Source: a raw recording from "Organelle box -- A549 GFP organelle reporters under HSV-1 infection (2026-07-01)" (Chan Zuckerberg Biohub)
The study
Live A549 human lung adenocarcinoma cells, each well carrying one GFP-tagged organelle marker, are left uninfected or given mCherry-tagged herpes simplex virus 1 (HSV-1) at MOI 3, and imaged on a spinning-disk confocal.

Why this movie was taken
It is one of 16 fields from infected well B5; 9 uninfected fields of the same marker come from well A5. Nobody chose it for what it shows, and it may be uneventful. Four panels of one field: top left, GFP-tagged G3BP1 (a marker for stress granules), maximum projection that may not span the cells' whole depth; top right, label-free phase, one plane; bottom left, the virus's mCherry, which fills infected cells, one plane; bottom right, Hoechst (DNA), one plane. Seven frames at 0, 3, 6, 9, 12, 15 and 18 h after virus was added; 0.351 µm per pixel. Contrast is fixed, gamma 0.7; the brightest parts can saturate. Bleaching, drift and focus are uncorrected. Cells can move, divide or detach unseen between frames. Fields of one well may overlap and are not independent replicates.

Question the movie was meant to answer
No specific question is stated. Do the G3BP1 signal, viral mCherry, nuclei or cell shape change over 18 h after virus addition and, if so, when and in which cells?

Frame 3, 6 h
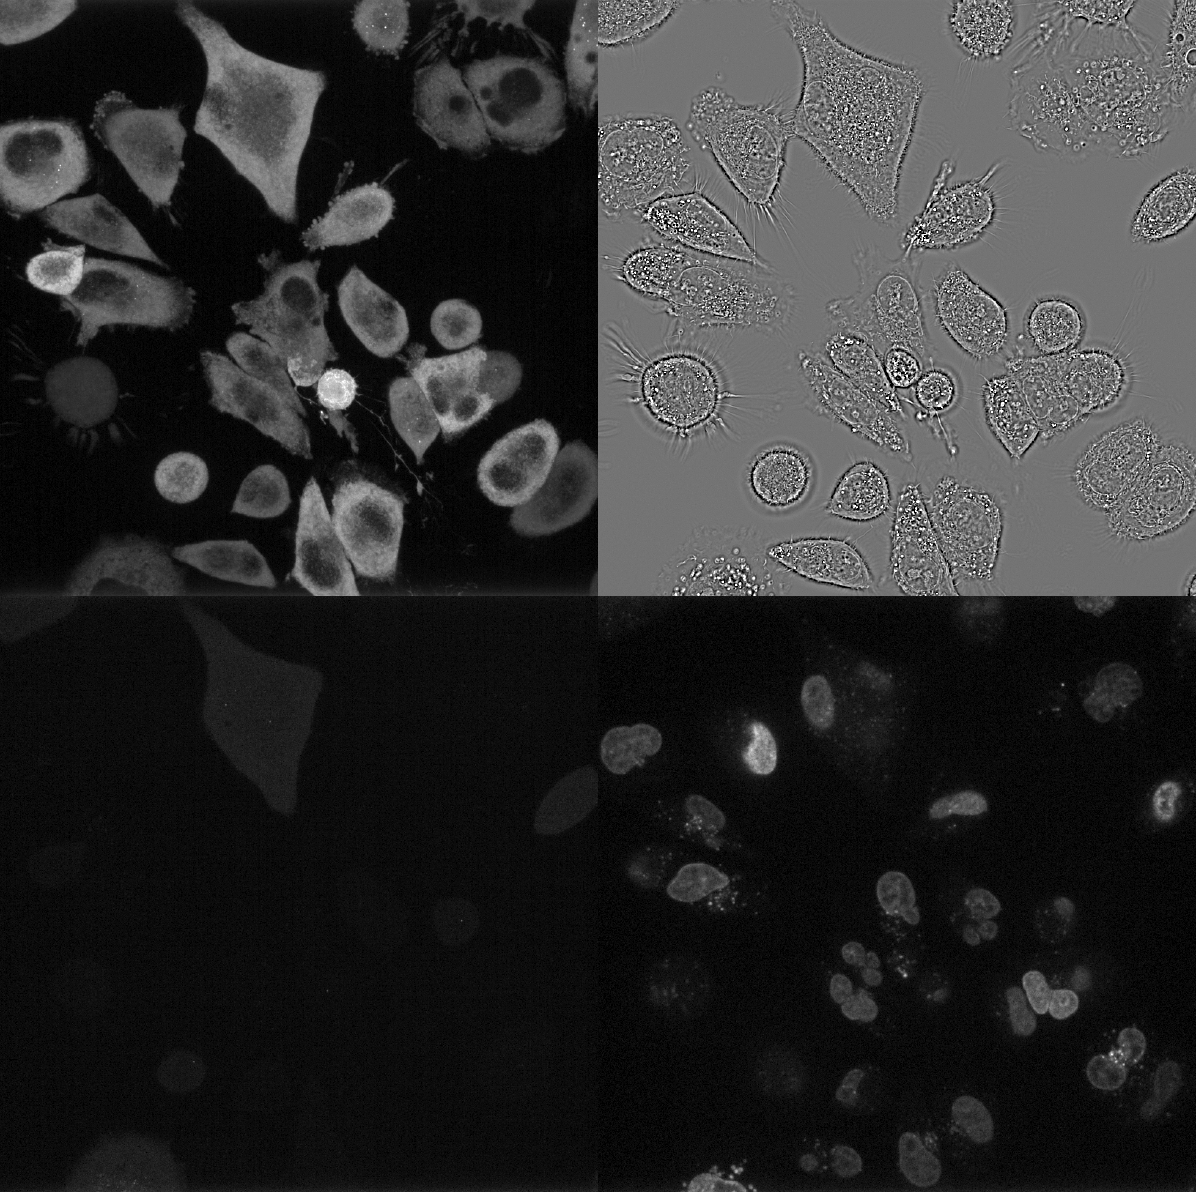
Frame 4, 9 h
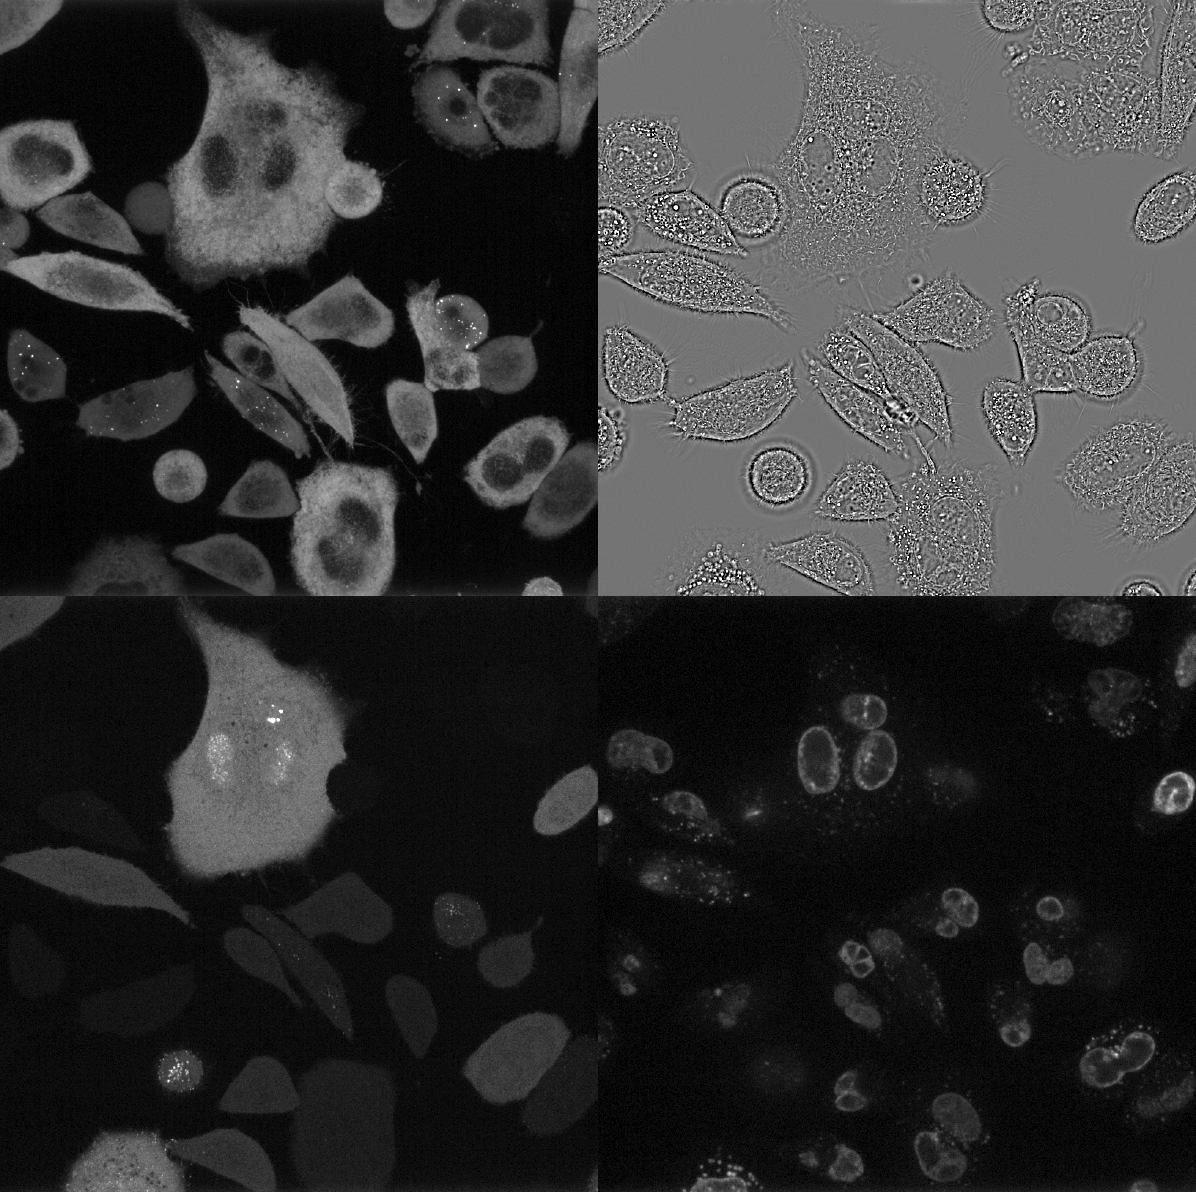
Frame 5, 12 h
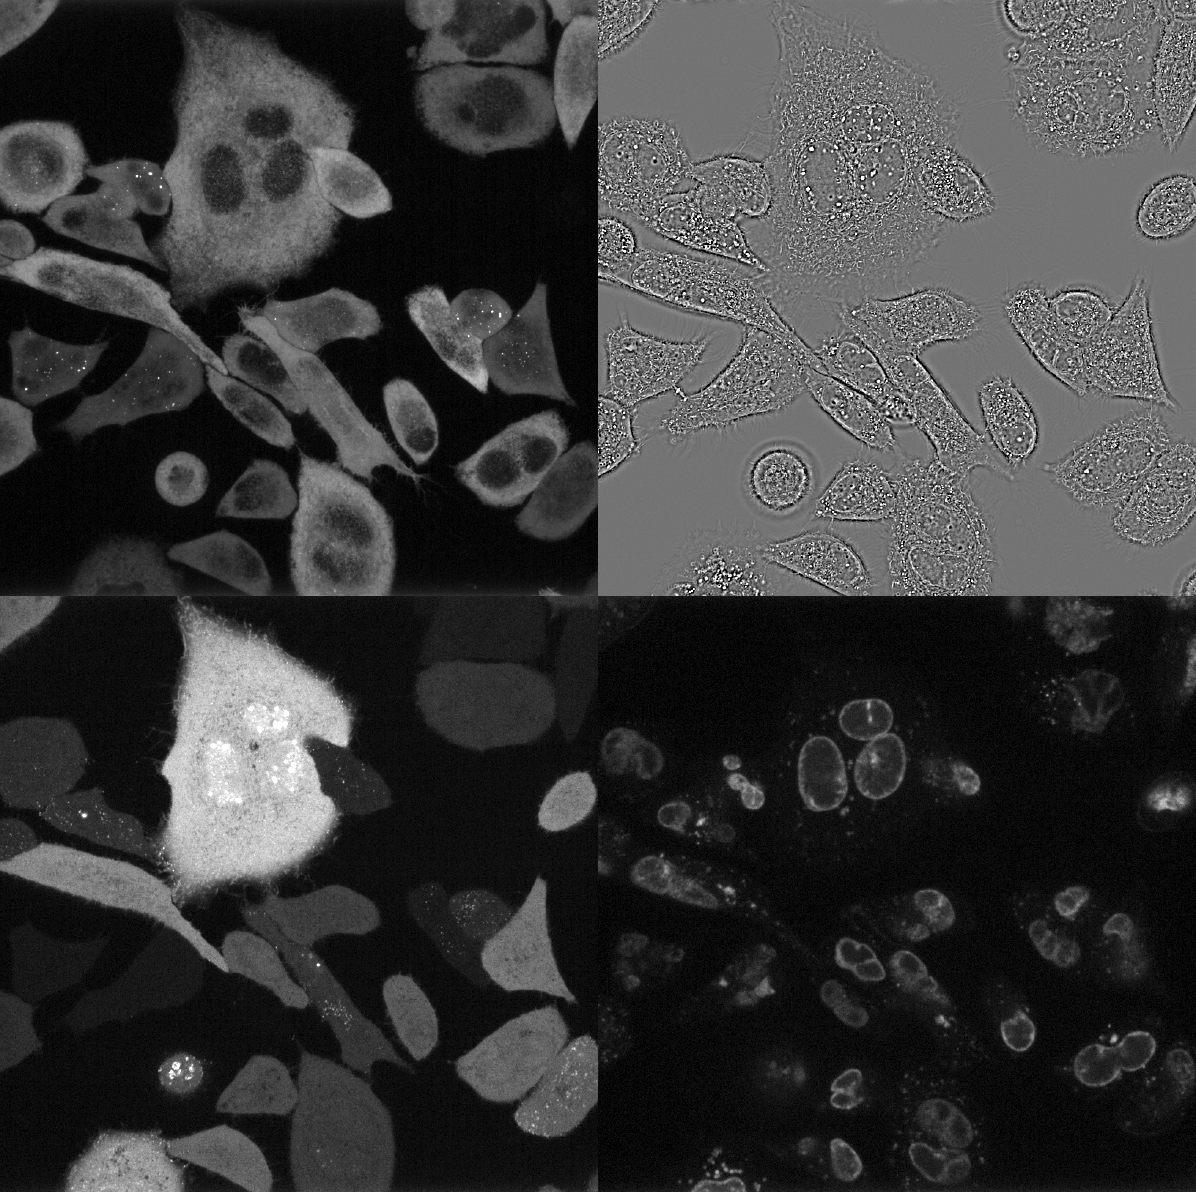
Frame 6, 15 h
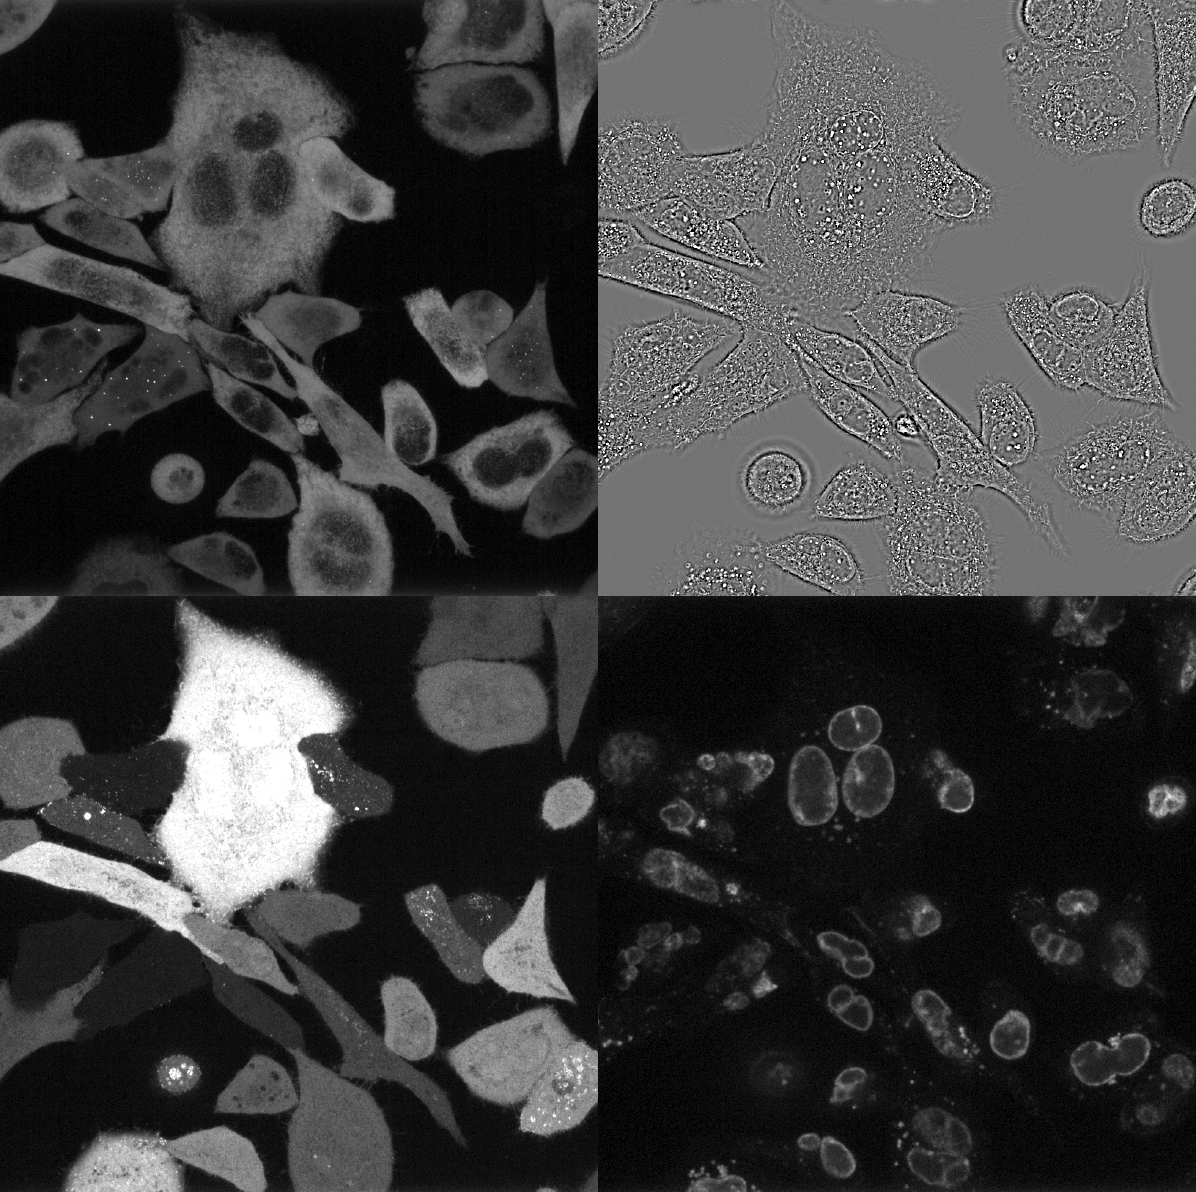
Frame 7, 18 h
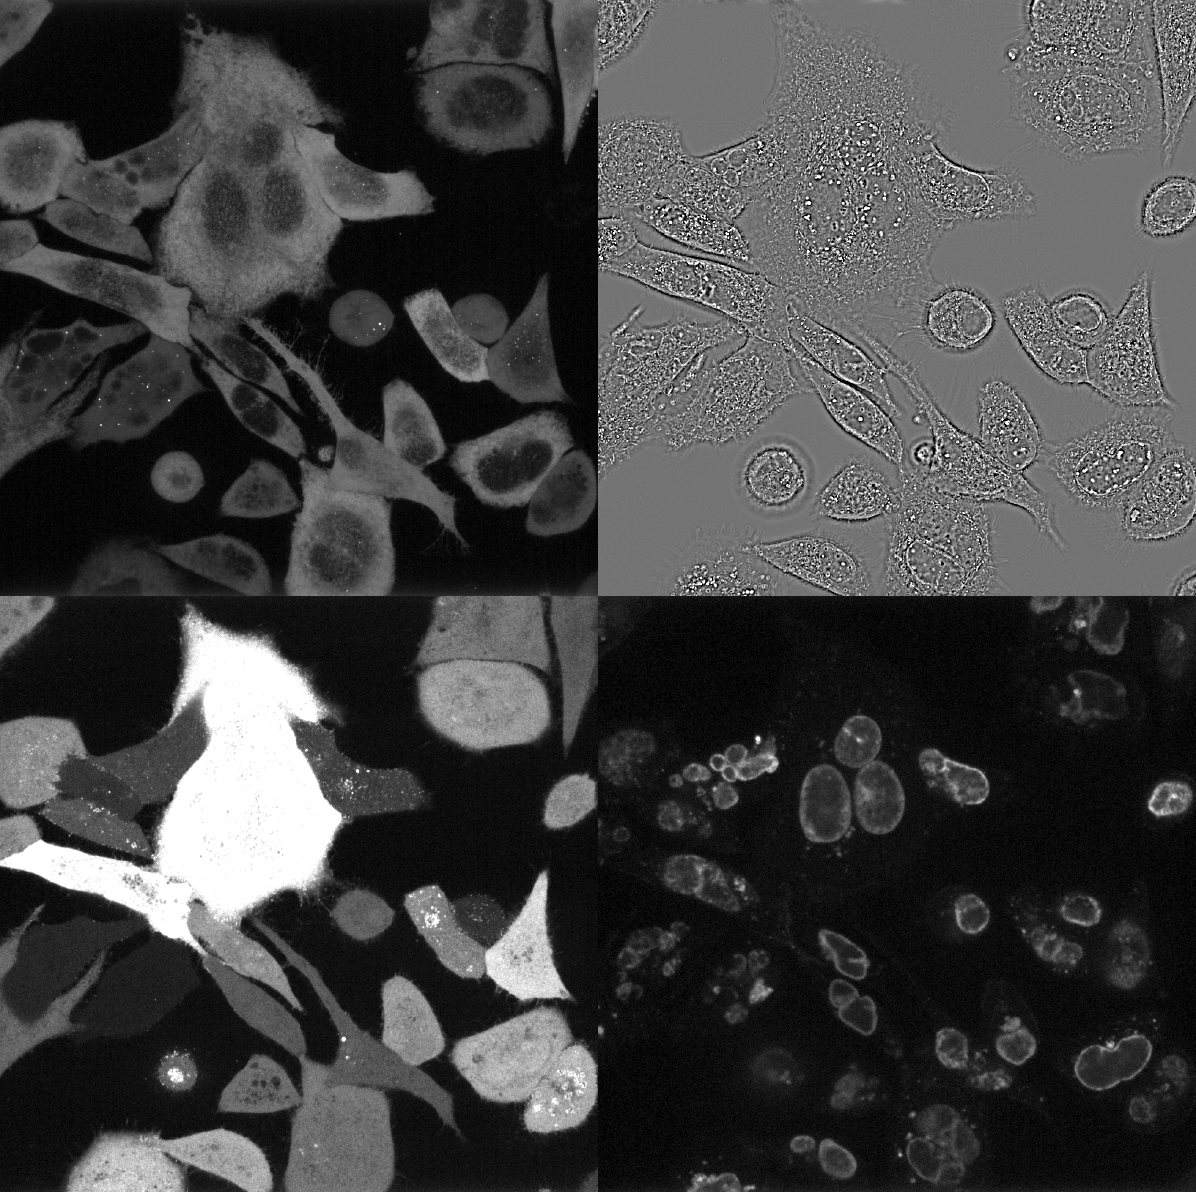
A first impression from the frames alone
Probable G3BP1 granules appear in cells at opposite ends of viral expression, but not in the most advanced cell. Seen: G3BP1 puncta first appear mainly in mCherry-poor cells. The triangular cell then gains about ten as its mCherry rises about fivefold (9-12 h) and keeps some to 18 h, while the polygonal cell keeps G3BP1 dispersed. Puncta were much sparser in the three uninfected fields measured. Known: other work reports that wild-type HSV-1 (F, KOS) did not accumulate stress granules but vhs-defective strains did. Inference: granule state may depend on the order in which host shutoff, dsRNA and viral eIF2α antagonists accumulate, rather than on total viral protein. Puncta composition is unknown.

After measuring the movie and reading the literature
Small G3BP1 dots favour cells expressing herpesvirus poorly
Nine hours after herpesvirus was added to one well, small bright dots of the stress-granule protein G3BP1 were found in 22 of 115 cell outlines with little viral fluorescence but in only 1 of 66 with more, and in none in an uninfected well; why is unknown.

Untested here, and needed for any mechanism: what the dots contain, whether PKR, PERK, STING or RNase L is required, and whether a mock inoculum or another well behaves the same. Everything infected comes from one well.

G3BP1 is diffuse in healthy cells and condenses when translation stalls or foreign RNA is sensed. The first reader saw dots in virus-poor cells and in one triangular cell whose viral signal was climbing, but not in the most advanced cell. That description holds. The triangular cell had no dots at 9 h and 6 strict (14 loose) at 12 h, while mCherry rose about 5.3-fold above background; it kept 7-8 strict to 18 h. The polygonal cell had no strict punctum in 5 of 5 frames; planted median puncta were found there 67-82% of the time. These are one cell each.

The wider pattern is firmer. In 4 of 4 infected fields dots rise from nearly none at 3 h to 6-31 per 100k cell pixels at 6 h and 15-59 at 9 h; three uninfected fields stay at or below 1.6 from 3 h. At 9 h, 22 of 115 dim segments (mCherry below 8) carry at least three, against 1 of 66 brighter ones; uninfected segments carry none. The association weakens later: 6 of 143 segments above 50 are punctate at 18 h. It is slight at 6 h, when little mCherry is visible.

Dim punctate segments had lower mCherry 3 h later at three of four steps (p 0.008-0.018), but not at 15-18 h (p 0.22), and starting levels were not matched. Either condensing cells restrain the virus, or arrested translation suppresses the reporter, or cells not yet infected are stressed; the movies cannot choose.

Artefacts: GFP is a maximum projection and mCherry a single plane. Puncta in the rounded triangle at 9 h could lie outside the projection. Out-of-plane cells would look dim, but the punctate dim cells A and B are flat and clearly outlined. Sampling every 3 h cannot order dots and viral rise. A looser detector blurred infected and uninfected fields; the contrast relies on the strict one, supported by eye. Overlap with mCherry or DNA spots is low. Dot size, 0.6 µm, is near the sampling limit.

The "order rather than total viral protein" idea is undecided: 0 of 12 automatically linked gains matched the triangle, and the 9 h population follows amount. Nearest known is PMC13431489: HSV-1 KOS induces G3BP1 puncta linked to low translation. What remains new is only the inverse relation to a viral reporter over time, in one well of A549 cells.

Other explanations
1. RNase L-dependent bodies rather than stress granules, as identity of the puncta (about 0.4; compatible with the main explanation). For: small G3BP1 foci are what A549 cells make when RNase L is active (PMC7008361). Against: size is at the sampling limit and no composition data exist.
2. Bystander or well-level stress, such as inoculum or cytokines (about 0.25). For: puncta precede visible mCherry; one well per condition; no mock inoculum. Against: strong cell-to-cell variation; dim area nearly vanishes by 18 h, so most cells later express virus.
3. Detection bias (about 0.03 for the 9 h contrast). Median planted puncta were recovered 0.78/0.84/0.67 in dim/mid/bright regions at 9 h and 0.66/0.81/0.85 at 12 h. The lower 9 h bright figure is a bias in the direction of the finding, but far too small to give 0 against 22-82 per 100k.
4. Projection and single plane (about 0.1 for the single triangular cell, less for the population). GFP is a maximum projection that may miss part of a tall cell, so puncta in the rounded triangle at 9 h could lie outside it; its round neighbour does show puncta. mCherry is one plane, so a cell partly out of plane reads too dim; cells A and B are flat, spread and clearly outlined in it.
5. Bleed-through or autofluorescent vesicles (about 0.03): low coincidence in a check.

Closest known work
Nearest: PMC13431489 (opened in part). HSV-1 KOS at MOI 1 induces G3BP1 puncta, including in live HT1080 cells with GFP-G3BP1; puncta go with low translation and need replication-competent virus. Same: GFP-G3BP1, HSV-1, a subset of cells. Differs: other cell line; in the passages I read, no viral reporter level per cell over time. Left as new: only the inverse, time-shifting relation to a viral reporter in A549 cells, in one well.
PMC4810271 (opened): review; no stress granules with HSV-1 F and KOS, but granules with vhs-defective strains; antagonists act at different times. The KOS statement is at odds with PMC13431489.
PMC7008361 (opened in part): small G3BP1 RNase L bodies in A549 after poly(I:C); no virus in the passages read.
PMC13426940 (opened in part): adenovirus mutants give stress granules or RNase L-like bodies in A549, wild type none.
PMC6821131 (opened in part): vhs limits dsRNA; vhs-null virus triggers PKR and granules.
PMC6513825 (opened in part): review listing HSV-1 as inhibiting granules.
PMC7307175, PMC11998503 (search results only, not opened): RNase L-driven antiviral granules; pseudorabies IE180 blocks granules.

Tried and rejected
A first detector (peak over local median) counted texture and nuclear speckle and gave uninfected fields higher density than infected ones; rejected. A ring-contrast detector still counted nuclear speckle: at its looser threshold uninfected fields (27-66 per 100k px) overlapped infected ones (19-109). The strict version was chosen after seeing those overlays, then checked on overlays and with planted puncta, so the infected/uninfected contrast depends on it, though it agrees with viewing by eye. A check returned no output and is not used. Overlap linkage loses cells that change shape and the segmentation splits large cells, so its counts are approximate. Folder other6 was already decoded; its place in the listing suggests A_5_0, and it has no mCherry signal.

